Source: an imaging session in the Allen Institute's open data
# Faint gratings drive most interneurons of visual cortex harder than strong ones

One might expect cortical inhibition to grow with the stimulus it has to restrain. In this patch of mouse primary visual cortex (V1), that held for only the first third of a second. After that, a faint grating kept the inhibitory cells far more active than one of eight or sixteen times the contrast. Two thirds of 779 interneurons preferred 10% contrast to 80%, and only 4% preferred the reverse. When the strong grating also moved fast, most interneurons fell below the activity they showed on a plain grey screen.

A taste for low contrast is a known trait of one interneuron class, the VIP cells. Here it ran through a sample labelled without regard to class, at every depth imaged. The session also revealed a superficial group of cells that became active when the mouse stopped running, and a final five minutes in which background activity collapsed.

## The circuit and the experiment

Cortical interneurons release GABA and fall into a few families. Parvalbumin (PV) cells inhibit the cell bodies of excitatory pyramidal neurons and broadly follow local excitation. Somatostatin (SST) cells inhibit dendrites and other interneurons. VIP cells mainly inhibit SST cells, which inhibit them in return. Lamp5 cells, common in layer 1, supply slower and more diffuse inhibition.

This eight-month-old male mouse expressed the calcium indicator jGCaMP8s in GABAergic neurons generally. No cell's family is known, so every assignment below is a guess. Eight planes, each 400 µm square, were imaged about 9.5 times a second at depths from 38 to 376 µm, roughly layer 1 to layer 4.

The mouse belonged to a learning study, but on this day it had no task. In a 63-minute session it watched gratings drift in eight directions, each shown for 2 s with 1 s of grey between. Two blocks varied contrast from 5% to 80% at a drift rate of 1 Hz. Two others varied drift rate from 1 to 15 Hz at 80% contrast. Six minutes of grey separated the halves of the session. The mouse ran for half the time, typically near 60 cm/s, in bouts lasting minutes. No pupil or eye measurements were available.

Unless stated otherwise, a response is the change from just before a grating to its last 1.5 s, as a percentage of the cell's average fluorescence above an estimated background. Shading and error bars in the figures are standard errors across trials or events.

## Most interneurons prefer low contrast

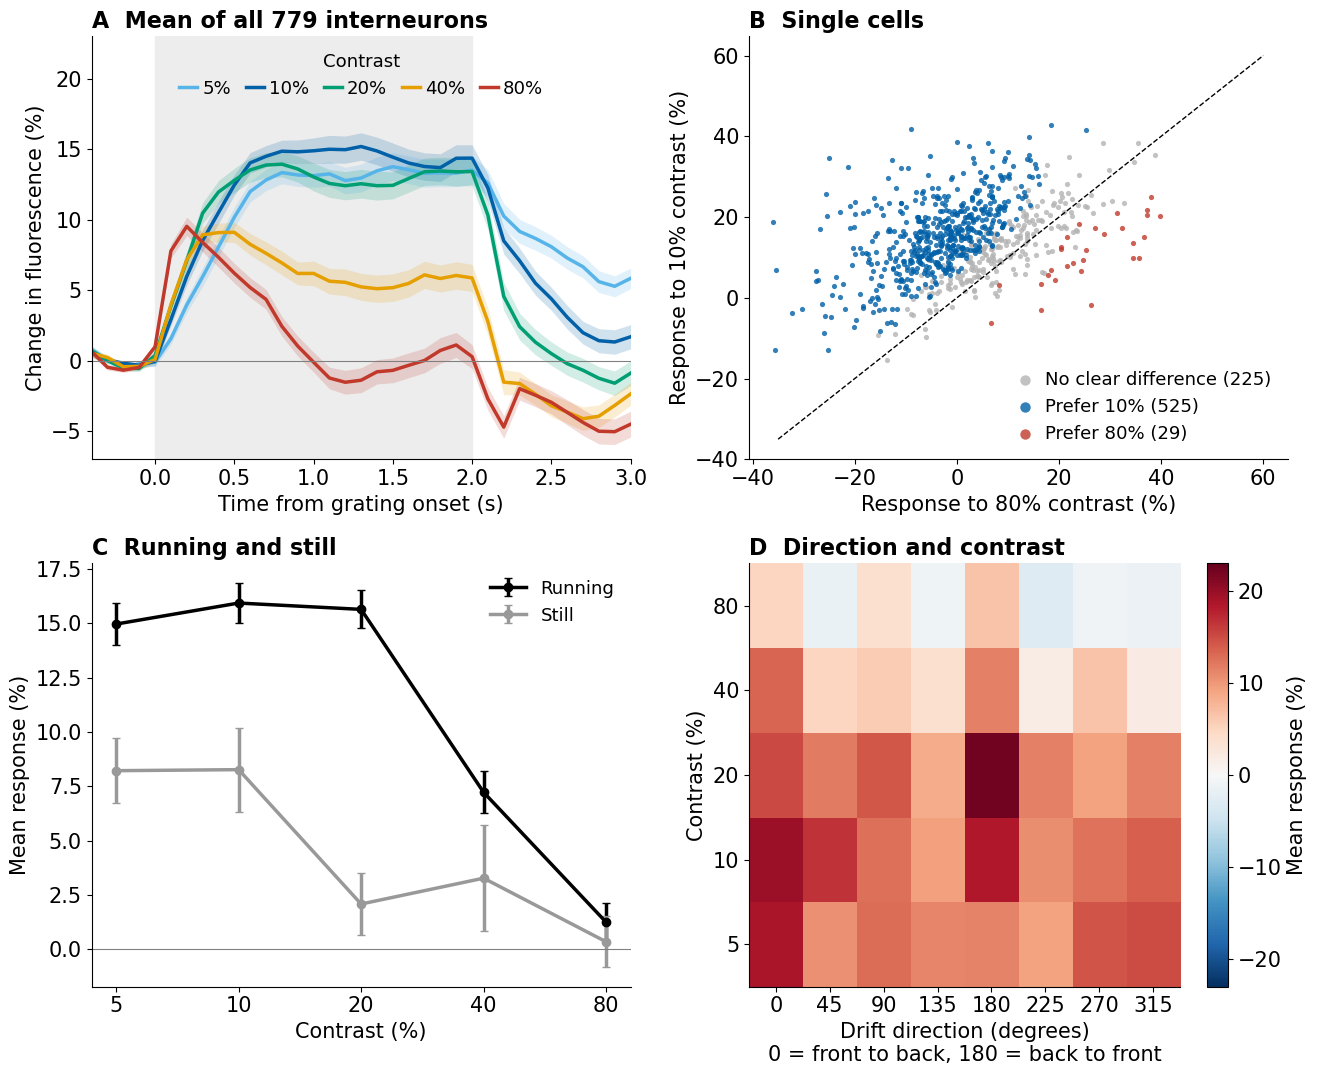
The average interneuron responded with a rise of 13% at 5% contrast, 14% at 10% contrast and 13% at 20% contrast. The response dropped to 6% at 40% contrast and to 1% at 80%, no more than on blank trials (3 ± 2%). That last average hid a split: the strongest grating raised 31% of cells and lowered 29%.

In all, 525 cells responded reliably more to 10% than to 80% contrast, and 29 did the opposite. Shuffled trials typically yielded no such cells. Of the cells that preferred low contrast in the first block, 98% leaned the same way half an hour later. The preference peaked in layer 2/3. It held for 87% of cells at 180–244 µm, compared with 47% in the top two planes and 61% in the bottom two.

Activity in the brief gaps between gratings was itself depressed. Compared with running on the long grey screen, running with a 10% grating put the population about 9 percentage points higher, and with an 80% grating about 8 points lower. By that measure, the preference was roughly half drive and half suppression.

Running did not create the preference, although strong gratings slowed the mouse a little. During running, the responses to 10% and 80% contrast were 16% and 1% (17.5% and 1.9% when it was unbroken). In the still mouse they were 8.3% and 0.4%, though there even blank trials rose by 6 ± 2%. Running mattered most at 20% contrast, which evoked 16% against 2% in stillness. Nor was the preference just glow from the surrounding axons and dendrites, which shared it. With that glow subtracted in full, the split was still 56% of cells against 5%.

Earlier work with the same kind of gratings found that VIP cells respond at low contrast and SST cells at high contrast. Layer 2/3 pyramidal cells, as a population, also favoured low contrast (Millman et al., 2020, PMC7591255). VIP cells are too small a minority to make up 87% of the interneurons at any depth, so other families very probably share the preference. A plausible mechanism is that faint gratings engage VIP cells, which hold SST cells down and let pyramidal cells fire. PV and other cells then follow the pyramidal cells. Strong gratings would recruit SST cells, which turn down excitation and most other inhibition together.

## The strong grating wins only the first 0.3 seconds

At the very start of a response, the cells behaved conventionally. The population reached half its peak about 0.07 s after an 80% grating appeared. It took 0.12 s at 40% contrast, 0.21 s at 20%, 0.28 s at 10% and 0.34 s at 5%. The strongest grating produced a burst in 54% of cells, peaking near 0.18 s.

The burst then collapsed. By 0.31 s the response to 10% contrast had overtaken it, and by 1 s it was gone. Faint gratings built a plateau that lasted as long as they did. The difference outlived the stimulus: late in the following grey second, the cells sat 6.5% above baseline after the faintest grating and 4.3% below it after the strongest. The burst itself depended on the previous grating. During running it was 9% after a strong, slow grating but only 3.5% after a faster one, which left a higher starting level.

The few cells that preferred high contrast started just as early as the rest. But they kept climbing while the majority fell, peaked near 0.7 s and stayed up until the grating ended. This fits fast feedforward excitation of both groups, after which the minority holds the majority down. It does not prove that the minority does the suppressing, since depressing input synapses could also end the burst.

## Horizontal motion is favoured, and direction is clearest at modest contrast

At contrasts of 5–20%, horizontal drift evoked a mean response of 18%, against 12% for the other six directions. The bias appeared in both blocks and during unbroken running. Of 465 cells tuned for direction, 58% preferred one of the two horizontal directions, where an even spread would give 25%.

The favoured direction seemed to change with contrast. At 5%, front-to-back motion (assuming the usual screen convention) was best for 38 of 91 tuned cells and back-to-front for only 8. At 20%, back-to-front was best for 120 of 231 and front-to-back for 29. This switch is tentative, because it rests on 11–15 trials per direction and much of the gap at 20% reflects unequal activity before the gratings. The front-to-back bias at the lowest contrast matches the one Millman and colleagues found in VIP cells.

The population's activity identified the direction of a held-out trial 57% of the time at 5% contrast, 82% at 20% and only 63% at 80%, with chance at 12.5%. The extra errors at high contrast were confusions between opposite directions: the orientation of the bars was identified about 90% of the time at both 20% and 80%. Suppression thus spared the orientation signal. It may blur which way the bars move, though unmeasured eye movements could also contribute.

## Fast motion suppresses the majority, most sharply at one depth

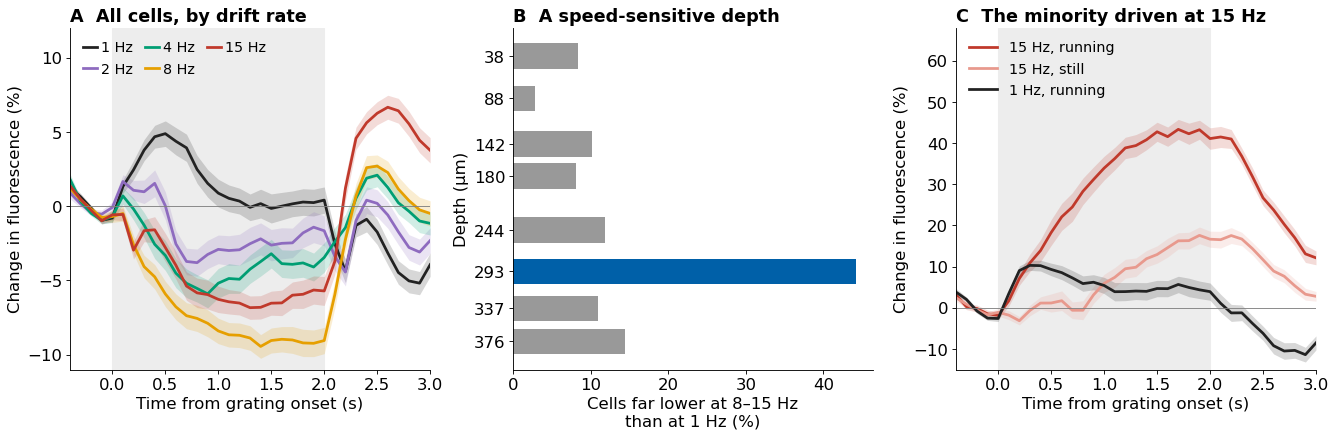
Speeding up the strong grating turned a small response into a negative one. The mean response was +1% at 1 Hz, −2.5% at 2 Hz, −4% at 4 Hz, −8% at 8 Hz and −6% at 15 Hz. At 8 Hz, which is 200 degrees per second, 68% of cells fell below their preceding level and 7% rose. Suppression occurred in both the running and the still mouse. When the 8 Hz grating vanished, the population was halfway to its rebound peak in 0.17 s. After 15 Hz it overshot its baseline by 6%. These interneurons are evidently active on a grey screen, and a fast pattern takes that activity away.

One depth stood out. At 293 µm, 57 of 129 cells (44%) responded at least 20 percentage points less to 8–15 Hz than to 1 Hz. Only 9% of cells in the other planes did, including about one in nine in the planes just above and below. These 57 cells rose by 6% at 1 Hz and fell by 20% at 8 Hz. Their moment-to-moment fluctuations were more alike than those of similarly bright cells in the same plane, with correlations of 0.18 against 0.06.

The excess appeared in both blocks, and the surrounding tissue showed no such peak. My guess is that these are PV cells near the border of layers 3 and 4, sharing an excitatory input that prefers slow motion. One plane in one mouse cannot establish a sublayer.

## A minority climbs while the rest fall

Ninety-two cells (12%) were driven by the 15 Hz grating, and strongly so. During running, cells of this kind rose by about 35% on trials not used to identify them, while a 1 Hz grating raised them by only 5%. In the still mouse, their response to 15 Hz shrank to about 9%. They were slow, taking 0.6 s to reach half their peak and at least 1.5 s to reach the top. The tissue around them dimmed slightly as they brightened.

About 60% of the cells that preferred high contrast belonged to this group, against only 6% of the low-contrast cells. Yet the group was mixed, because low-contrast cells were so numerous. About a third of its members preferred faint gratings, and only a fifth preferred strong ones.

SST cells are natural candidates, at least for that fifth. They are known to prefer large stimuli and to respond to them more during running (Dipoppa et al., 2018, PMC5946730), and their facilitating excitatory inputs would suit a slow climb. Two observations count against this group being the sole source of the suppression. It was driven best at 15 Hz, whereas suppression was deepest at 8 Hz. And in the still mouse it hardly rose until almost a second had passed, by which time suppression was well established. Part of the fall probably reflects excitation withdrawn earlier in the pathway.

## Running recruits most cells, but rest has its own superficial population

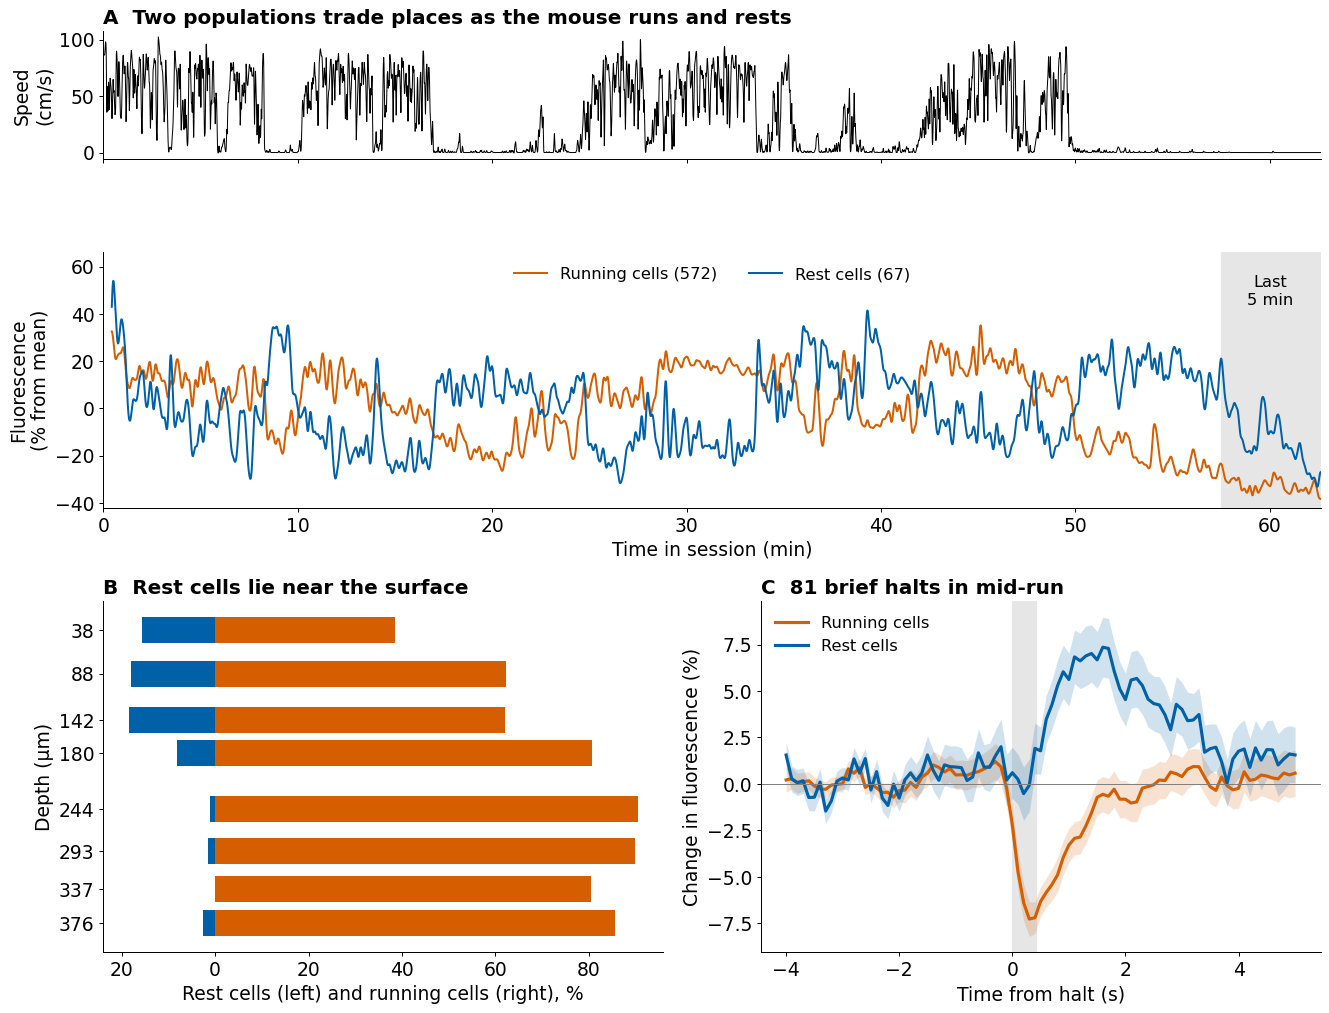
With stimulus and slow drift allowed for, 572 cells (73%) were more active during running, by a median of 22% of their average fluorescence. Another 67 (9%) were more active at rest, by a median of 20%. The two groups, called running cells and rest cells here, traded places with each long bout. A cell's allegiance was very stable, with a correlation of 0.95 between the halves of the session. It also did not need gratings: 88% of rest cells kept their sign on the grey screen, though the mouse was still for only half a minute of it.

Rest cells were almost all superficial. They made up 17% of cells at 38–142 µm (54 of 310), but only 1% at 244 µm and deeper (5 of 371). In the topmost plane the two tendencies cancelled, so running barely changed mean activity there. At 244 µm it raised activity by 25%. The tissue immediately around the rest cells brightened with running while they themselves dimmed.

The taste for low contrast crossed this divide: 44 of the 67 rest cells preferred faint gratings, just like the running cells. Across all cells, the effect of running barely predicted contrast preference (rank correlation 0.07), although that figure pools opposite trends, from about +0.4 at 38 µm to −0.4 at 180 µm.

Work that identified interneurons by their genes found that some superficial types are most active at rest. These include a subtype of Lamp5 neurogliaform cell and a putative layer 1 VIP type. Rest-preferring types also tend to express more inhibitory receptors for acetylcholine (Bugeon et al., 2022, PMC9279161). Acetylcholine released during running could therefore excite the majority while quieting these cells. If so, stopping changes which cells supply inhibition to the upper layers, and does not simply lower it.

## A half-second halt moves the two groups in sequence

The mouse interrupted fast running with 81 brief halts, lasting a median of 0.4 s. Running cells dipped by 7%, reaching their low point 0.3 s after the wheel stopped. Rest cells rose by 7% but peaked only at 1.6 s, when the mouse was already back to about 40 cm/s. Both changes exceeded anything seen in 1,000 matched sets of random moments during running.

Neither group warned of a halt. In the second before the mouse began to slow, running cells changed by 1.1 ± 0.7% and rest cells by 0.6 ± 1.1%, and no single cell changed reliably. These interneurons followed the action and gave no sign of preparing it.

A simple shift of the brain out of focus should brighten some cells and dim others at the same moment, so the delay argues against that explanation. It would fit running cells losing a fast excitatory drive, while rest cells escape more slowly from a neuromodulator or from their neighbours' inhibition.

## In the last five minutes, background activity collapsed

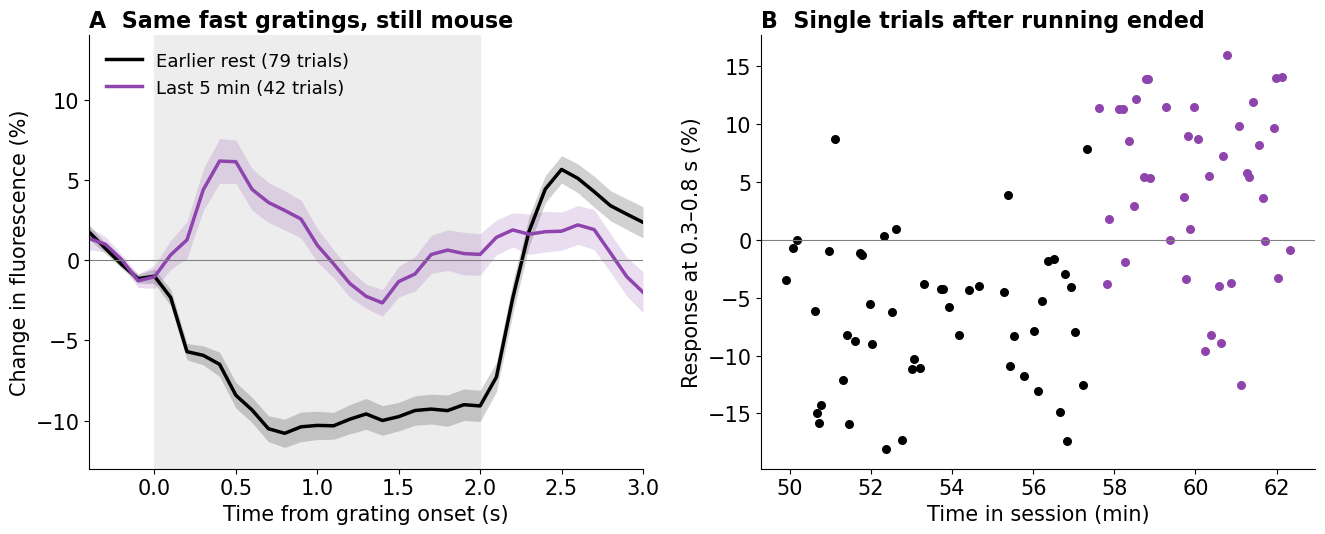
The mouse stopped running for good at minute 50. For the next seven minutes the rest cells were high, as in earlier rests. Then, with the wheel almost perfectly still, they fell too, from 15–20% above their session average to 14% below it. Running cells sank further, from 19% below to 35% below.

The visual response changed within about a minute. During earlier rest, 8–15 Hz gratings had lowered the population by 8.6% at 0.3–0.8 s after onset. It now rose by 4.6% in that window, with a rise on 30 of 42 trials against 7 of 79 before, and the sustained fall disappeared. But the starting level was 22 points lower, so even the new peak lay below the old suppressed level. The eyes were still receiving the stimulus, since slow gratings still left the cells more active than fast ones. Fading of the indicator could lower the baseline, but it could not turn a fall into a rise.

My guess is that the mouse became drowsy, and that little background activity was left to suppress. The brief rise may be a weak excitatory input showing through, or merely recovery from the previous grating: all four blank trials in the last block rose by 12–17% in the same window. If drowsiness is right, the rest cells mark quiet alertness, unlike the types of Bugeon and colleagues, which were most active at the lowest arousal. This was a single episode, noticed after the fact, with no pupil record to confirm it. It suggests that a motionless mouse can harbour two quite different cortical states.

## How far the picture holds

Changes in blood volume can dim fluorescence during visual stimulation, even with a label that does not report activity (Yogesh et al., 2025, PMC12119086). They may contribute to the slow declines here, but they explain the main effects poorly. Recovery took a fraction of a second, and 82% of the cells driven at 8 Hz had a suppressed neighbour within 40 µm. Counting only discrete calcium transients preserved the low-contrast preference and the lower activity at 8 Hz than at 1 Hz. It did not show the fall below the preceding grey, which therefore rests on changes in steady fluorescence.

Calcium is also an indirect measure of firing, especially in fast-spiking cells, and a count of active interneurons is not a measure of the inhibition a pyramidal cell receives. A few strongly driven cells could outweigh many quiet ones. What this session shows is that strong stimuli concentrated sustained inhibitory activity in a minority, while faint ones spread it across most of the population.

